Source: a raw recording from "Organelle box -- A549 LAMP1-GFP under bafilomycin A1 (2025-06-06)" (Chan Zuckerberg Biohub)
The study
Live A549 human lung adenocarcinoma cells, with LAMP1 endogenously tagged with GFP, were given bafilomycin A1 (5 or 50 nM), which blocks lysosomal acidification, or the vehicle DMSO. Imaging began about 3 h or 20 h after treatment, with nine fields per condition.

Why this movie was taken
It is one field of the 5 nM, 3 h condition, in uninfected cells; it was not chosen for what it shows and may be uneventful. Top left: LAMP1-GFP (lysosome marker). Top right: brightfield, one plane. Bottom left: nuclear stain. Bottom right: merge, GFP green and nuclei magenta. Spinning-disk confocal, 0.349 µm per pixel. There are only four frames, at 3, 4.65, 5.65 and 6.65 h after treatment, so the drug is present throughout, there is no pre-treatment frame, and cells can move, divide or detach unseen between frames. GFP is a maximum projection that may not span the whole cell depth. Fluorescence is reduced in size and shown at gamma 0.7 with fixed contrast; the brightest parts can saturate. Bleaching, drift and focus are not corrected. Fields of one well may overlap and are not independent replicates.

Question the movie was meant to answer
What do the number, size, brightness and position of LAMP1-GFP structures, and the cells themselves, look like between 3 and 6.65 h in 5 nM bafilomycin A1, and does anything change?

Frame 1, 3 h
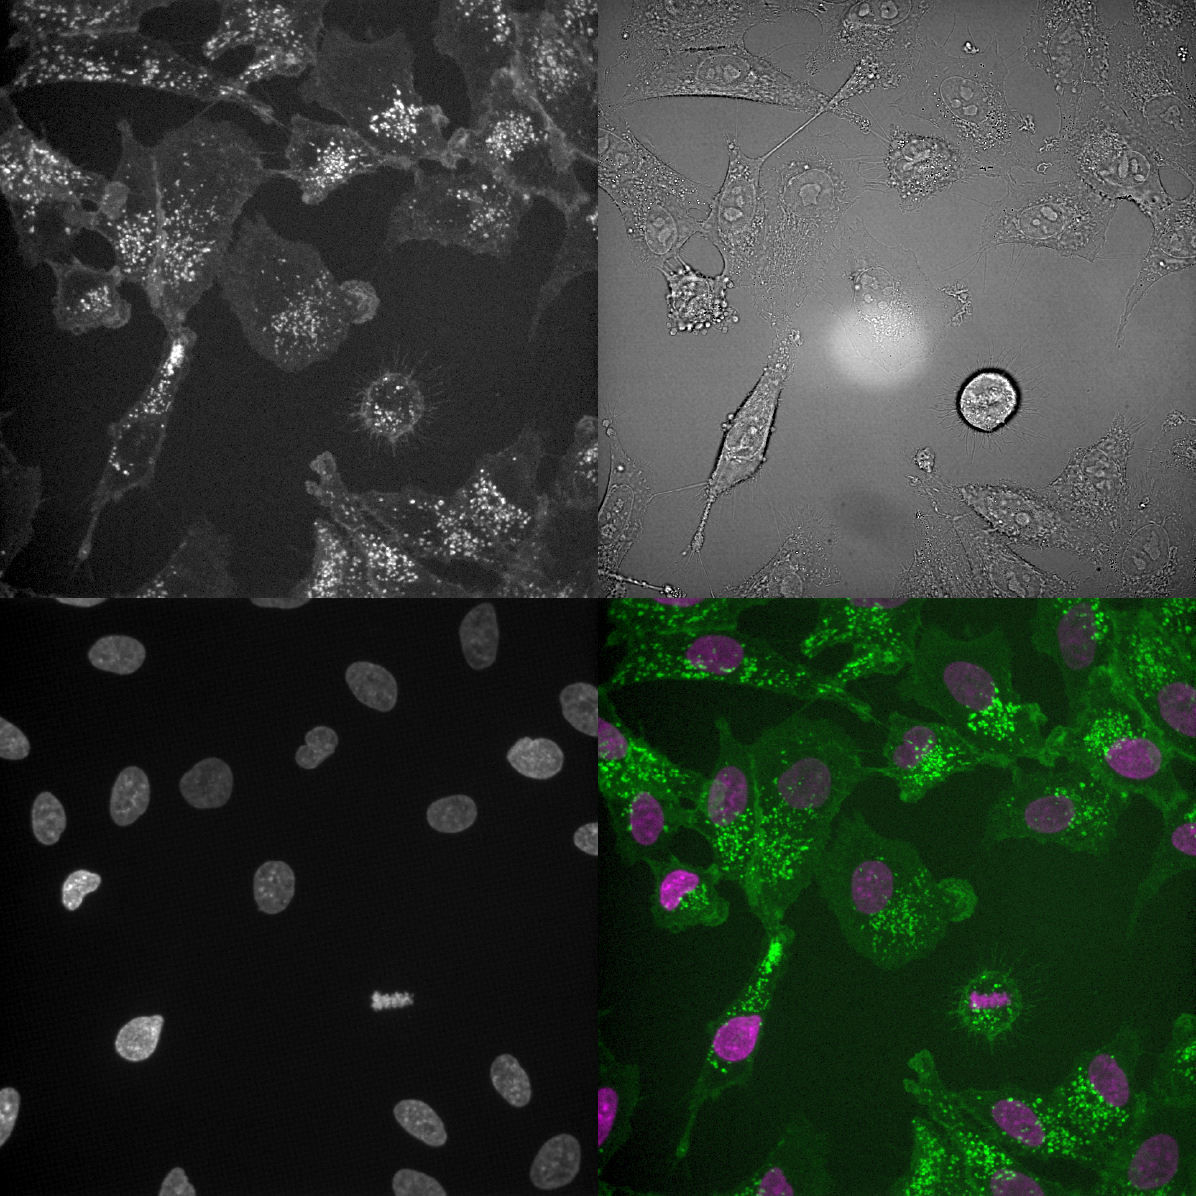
These A549 cells are sorting and degrading material in late endosomes and lysosomes, whose limiting membranes carry LAMP1. Normally the V-ATPase pumps protons into these organelles, and the acid activates their hydrolases; motors on microtubules set their position, dynein drawing them toward the centrosome and kinesins carrying them outward. Bafilomycin A1 blocks the V-ATPase, so undigested cargo may build up and lysosomes may swell, multiply or move. LAMP1-GFP reports the membrane compartment, not its pH, so it cannot show how fully 5 nM has stopped acidification.

After 3 h of drug, most cells hold many separate LAMP1 puncta, often massed at one side of the nucleus, probably around the centrosome, with others scattered outward. Long cells string them along their axis, and one packs them densely in the process on one side of its nucleus. Fainter LAMP1 outlines cell edges, consistent with some at the plasma membrane. No giant vacuoles stand out. Most cells in a vehicle field at 3 h show much the same discrete, juxtanuclear pattern, so nothing here is plainly a drug effect, though there is no pre-treatment frame.

Most cells are spread and adherent. One has rounded into metaphase, its chromosomes aligned in a plate about 14 µm long seen edge-on, retraction fibres anchoring it and lysosomes distributed around the spindle. Another is shrunken and covered in blebs, with a compact, bright, indented nucleus. It may be stressed or respreading after a division; vehicle-treated cells bleb in the same way at 3 h, so bafilomycin is not needed to explain it.

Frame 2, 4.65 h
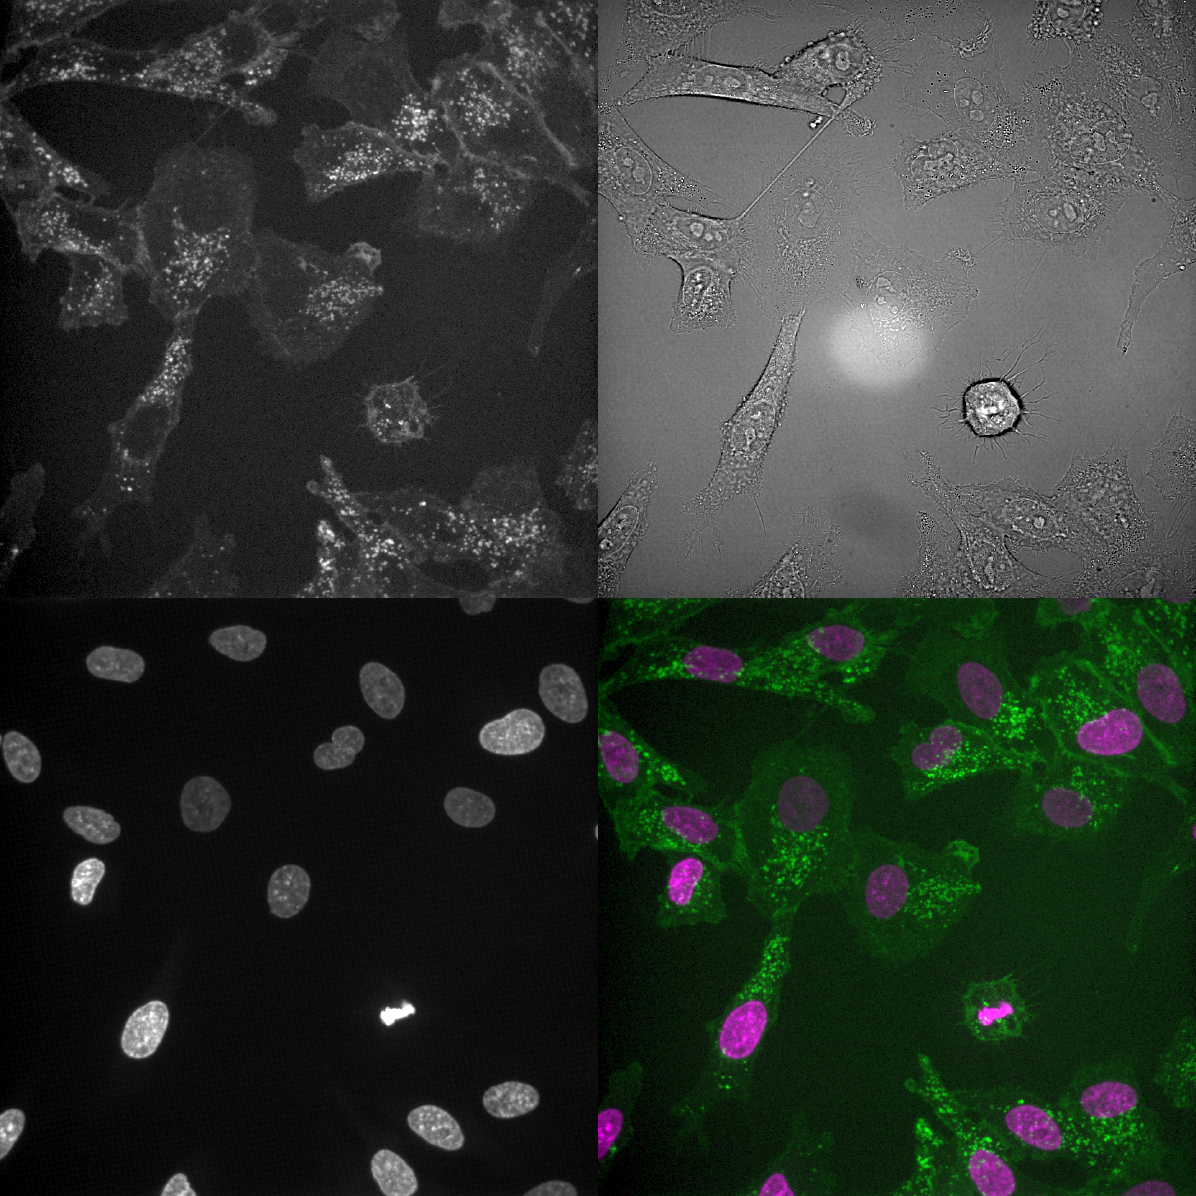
The mitotic cell has not entered anaphase. It is still round, and its chromosomes form one plate 1.65 h after they were already aligned. Unperturbed metaphase usually takes well under an hour, so this cell is probably delayed, perhaps by the spindle checkpoint. Its plate is only slightly shorter, about 13 rather than 14 µm; it stains much more brightly, but the dye is also still accumulating in many other nuclei, so brightness does not show extra compaction. The cell body has contracted to an angular shape on its retraction fibres. Bafilomycin, light or dye toxicity could each contribute, and one cell cannot separate them. A metaphase cell in another field of this well did separate its chromosomes into two nuclei by 4.65 h, so 5 nM does not stop every anaphase.

The blebbed cell has lost its blebs and spread, so its blebbing was reversible and not the start of death; its nucleus remains compact and bright.

Lysosomes remain discrete puncta without giant vacuoles. In the elongated cell, the dense mass in one process has loosened into separate puncta along it, so transport probably continues as the cell broadens. Puncta are dimmer in many cells, but vehicle-treated cells fade over the same interval too, so I would not infer LAMP1 loss. Neighbouring cells still migrate and stay spread.

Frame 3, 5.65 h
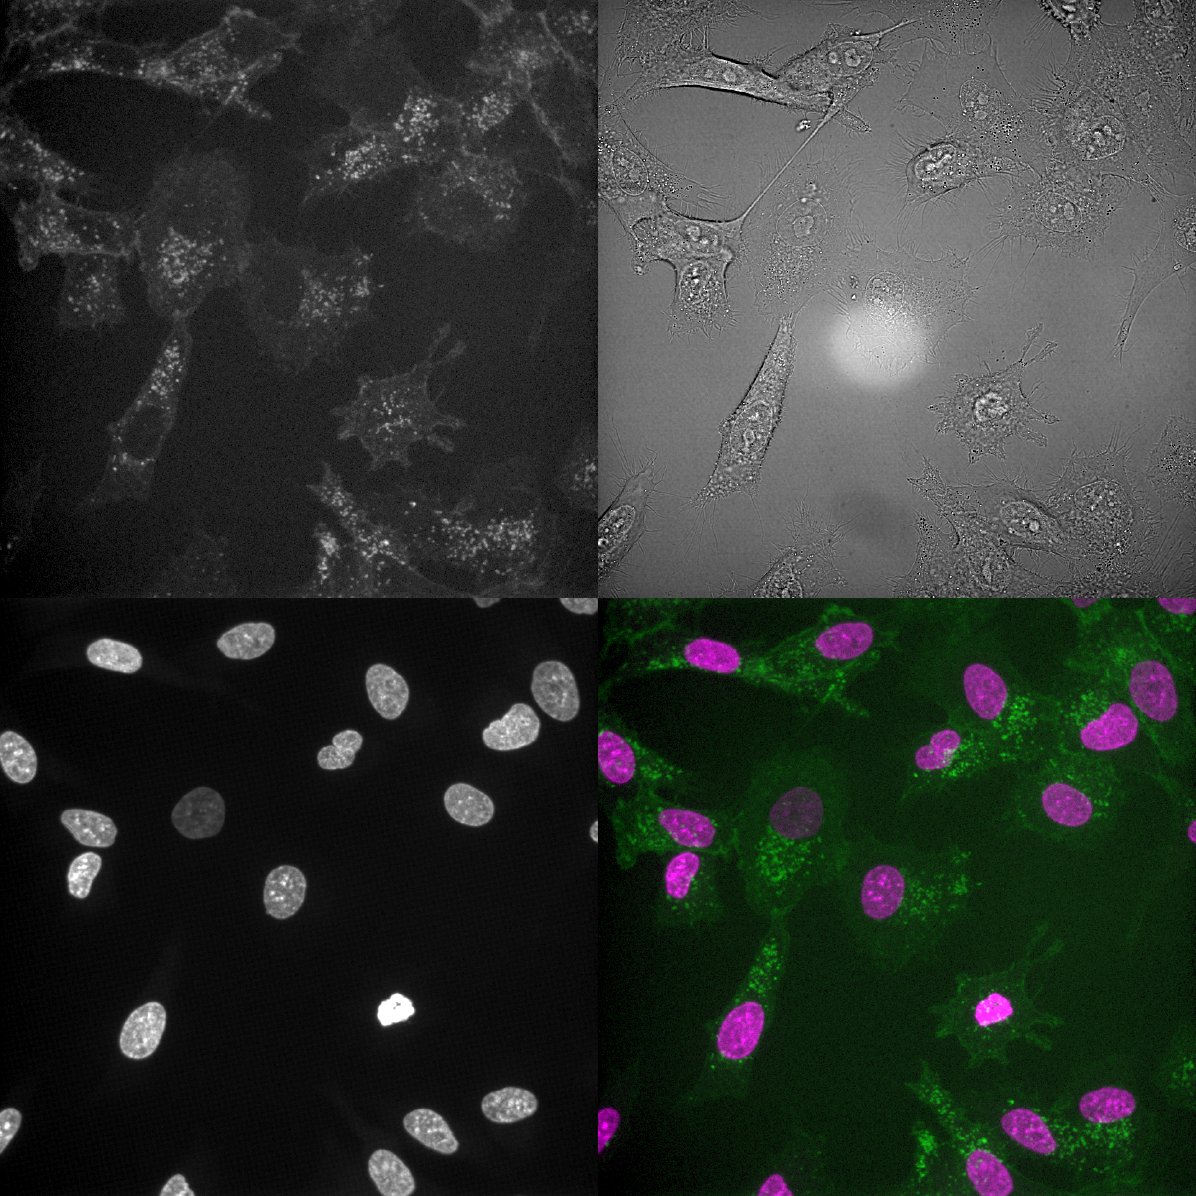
The mitotic cell has flattened without dividing. Its body has put out broad protrusions along its old retraction-fibre footprint, yet its chromatin remains one bright, lobed mass with no sister set nearby. Relaxed cortical tension and renewed adhesion normally accompany falling cyclin B–CDK1 activity, so after at least 1.65 h in metaphase this may be mitotic slippage, which would leave a single cell with doubled DNA. The chromatin does not prove it. The mass keeps the old plate's length, about 13 µm, while its apparent width has grown from about 5 to 10 µm, as expected if a still-condensed plate were tipping over as the cell flattened. Failed anaphase followed by re-fusion, unseen in the gap, is also possible: SiR-Hoechst, a common live DNA dye, can obstruct chromosome segregation and cytokinesis under imaging light [PMC10509460], though the stain used here is not named. The cell's LAMP1 puncta now lie mainly around the chromatin.

The formerly blebbed cell stays spread. Its nucleus stands out less mainly because its neighbours have caught up: typical nuclear staining has nearly doubled since 4.65 h, probably through continued dye uptake, and vehicle cells brighten too.

Elsewhere lysosomes keep their perinuclear or polarised positions without obvious swelling. LAMP1-GFP has faded on both puncta, to about 40% of 3 h, and diffuse cell membrane, to about 60%. Vehicle cells lose diffuse signal to a similar degree, favouring bleaching or focus over drug-driven lysosome loss.

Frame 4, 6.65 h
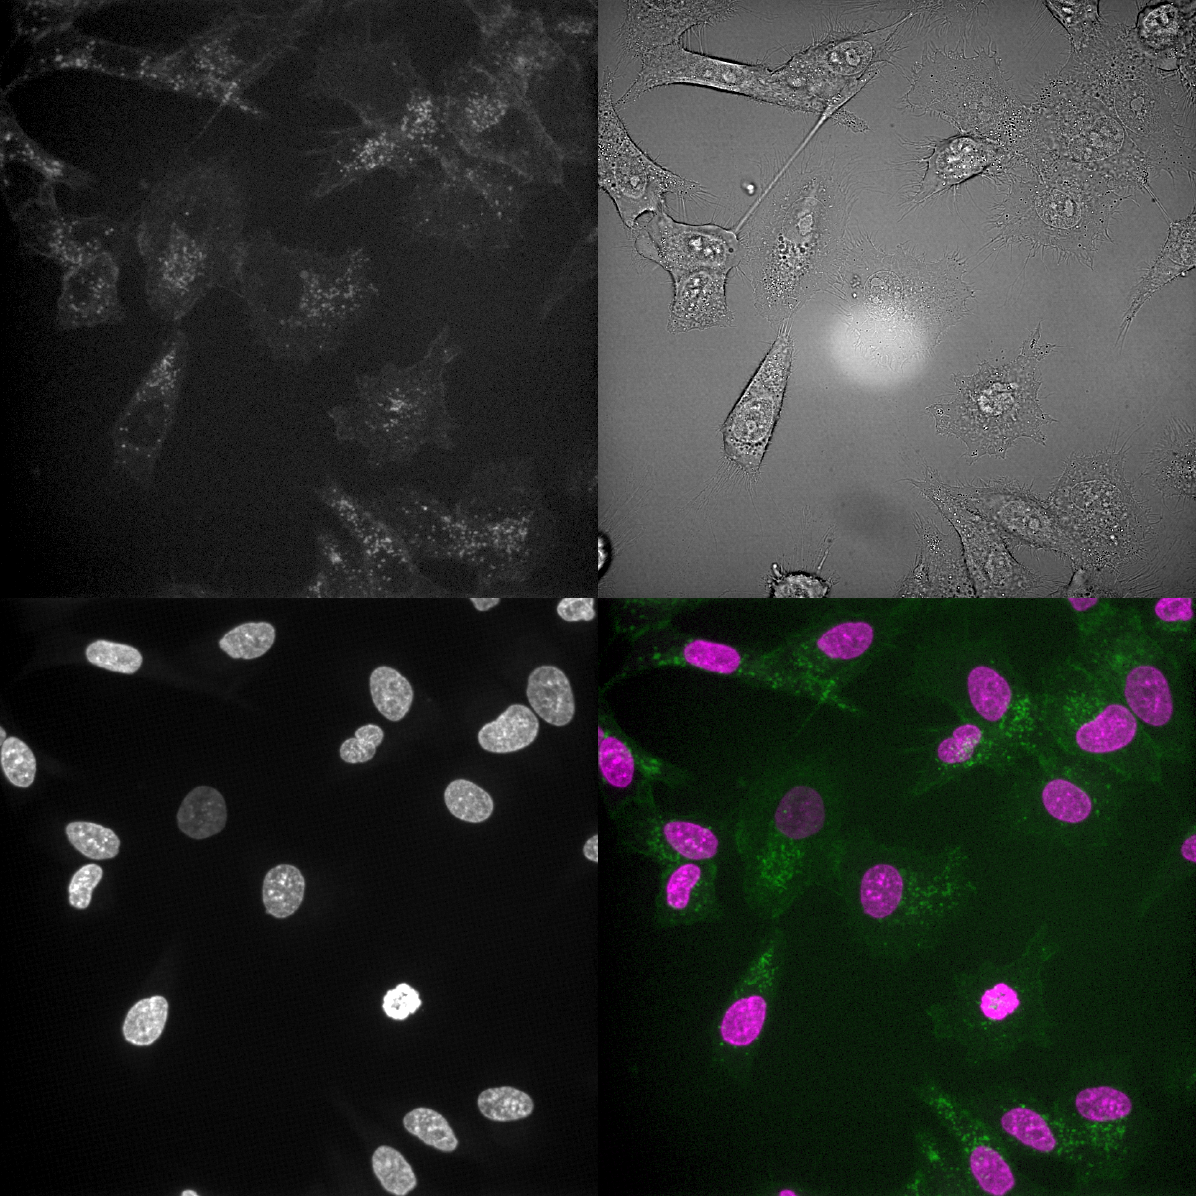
The former metaphase cell keeps spreading but still hasn't divided: its membrane now fills in between the protrusions, and LAMP1 puncta gather beside or over one chromatin mass. That mass has become nearly round, about 13 by 11 µm, with a knobbly rim and darker gaps, yet stays far more compact than neighbouring nuclei. It may be re-forming as one multilobed nucleus after slippage, but its diameter still matches the original plate's length, so chromosomes still condensed in a rosette and now seen end-on fit at least as well. Spreading shows cortical relaxation and re-adhesion, but does not prove mitotic exit.

The large cell with the faintly stained nucleus has suddenly formed a cluster of round vacuoles or droplets up to about 2 µm wide beside its nucleus, seen in brightfield. LAMP1-GFP does not fill them or clearly ring them, so they may be swollen endosomes, other vacuoles or lipid droplets. A vehicle-treated cell also holds dark vacuoles now.

The elongated cell draws in its broad end, leaving retraction fibres as its nucleus shifts slightly toward the tapered end, which fits continued migration. Three cells near the field's margins have contracted or rounded, perhaps retracting, entering mitosis or becoming stressed; vehicle cells do this too.

Elsewhere LAMP1 compartments remain discrete and keep their positions. Puncta have faded to about 30% of 3 h and diffuse membrane signal to about half; the diffuse loss is the same in vehicle, so bleaching or focus explains much of it.

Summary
LAMP1 marks late endosomal and lysosomal membranes. Normally the V-ATPase acidifies these organelles so they can digest cargo, while microtubule motors set their position. Bafilomycin blocks the pump, but LAMP1-GFP does not report pH. At 3 h, cells carry many discrete puncta, often massed beside the nucleus. By 4.65 h the elongated cell's dense cluster has loosened along its process. Through 6.65 h most other cells keep perinuclear or polarised lysosomes, while GFP fades, more on puncta than on diffuse membrane. Most cells stay adherent and some migrate; a blebbed cell has spread by 4.65 h.

One cell holds an aligned metaphase plate at 3 h and at 4.65 h. By 5.65 h it has spread around one compact chromatin mass, which is round and knobbly at 6.65 h. No division is seen, so it is delayed in mitosis, slipping out of it, or has failed to divide. At 6.65 h one large cell shows new brightfield vacuoles or droplets, and three cells near the field's margins have contracted or rounded.

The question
The movie answers this partly. All four frames show many small, separate LAMP1 compartments, mostly perinuclear or polarised, with no giant LAMP1-ringed vacuoles; the 2 µm bodies in one cell at 6.65 h are not clearly LAMP1-bounded. Position changes are local: the cluster loosening between 3 and 4.65 h, and lysosomes gathering near the chromatin of the mitotic cell at 5.65–6.65 h. By 6.65 h puncta keep about 30% of their 3 h brightness and diffuse membrane about half. One vehicle field loses diffuse signal equally and its puncta fade as well (apparently less, but they saturate at 3 h), so bleaching or focus explains much of the loss, and trends in number and size are unreliable. Vehicle cells also bleb at 3 h, brighten in nuclear stain and sometimes contract by 6.65 h. Cell shape clearly changes in some cells, but nothing here is shown to be a bafilomycin effect. One field per condition cannot exclude a small one, and early changes could precede 3 h.

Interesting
1. The metaphase cell spreads with its chromatin still compact and undivided (4.65–6.65 h). The chromatin keeps the plate's 13 µm length as it changes from a bar to a disc, so a condensed plate turned end-on is as likely as a tetraploid nucleus re-forming after slippage. I am confident of the delay, not of slippage. Metaphase cells in another 5 nM field and a 50 nM field separated their chromosomes by 4.65 h, so the drug does not uniformly block anaphase; dye and light are alternatives, since SiR-Hoechst under illumination can obstruct segregation [PMC10509460]. Imaging every 3–5 min with cyclin B1 and nuclear-envelope reporters, in drug and DMSO and at varied light and dye doses, would test it.

2. The blebbed cell spreads between 3 and 4.65 h while keeping a small, bright, indented nucleus. Vehicle cells also bleb at 3 h, and one spreads by 5.65 h, so handling or the start of imaging may cause it; it could also be a new daughter cell, though no sister is identified. Earlier imaging with FUCCI and a caspase reporter would separate these.

3. One large cell's nucleus stays dim, rising about 1.6-fold by 6.65 h while a pale neighbour rises 2.4-fold, and the same cell forms the vacuoles or droplets at 6.65 h. It may take up less dye or export more, perhaps through ABCG2, which exports Hoechst [PMC5381900]; lower DNA content or chromatin state seems less able to explain the divergence. The difference is clear, the cause and any link to the vacuoles speculative. An ABCG2 inhibitor with fixed-cell DNA staining would test the first, and a lipid-droplet dye with an endosome marker the second.

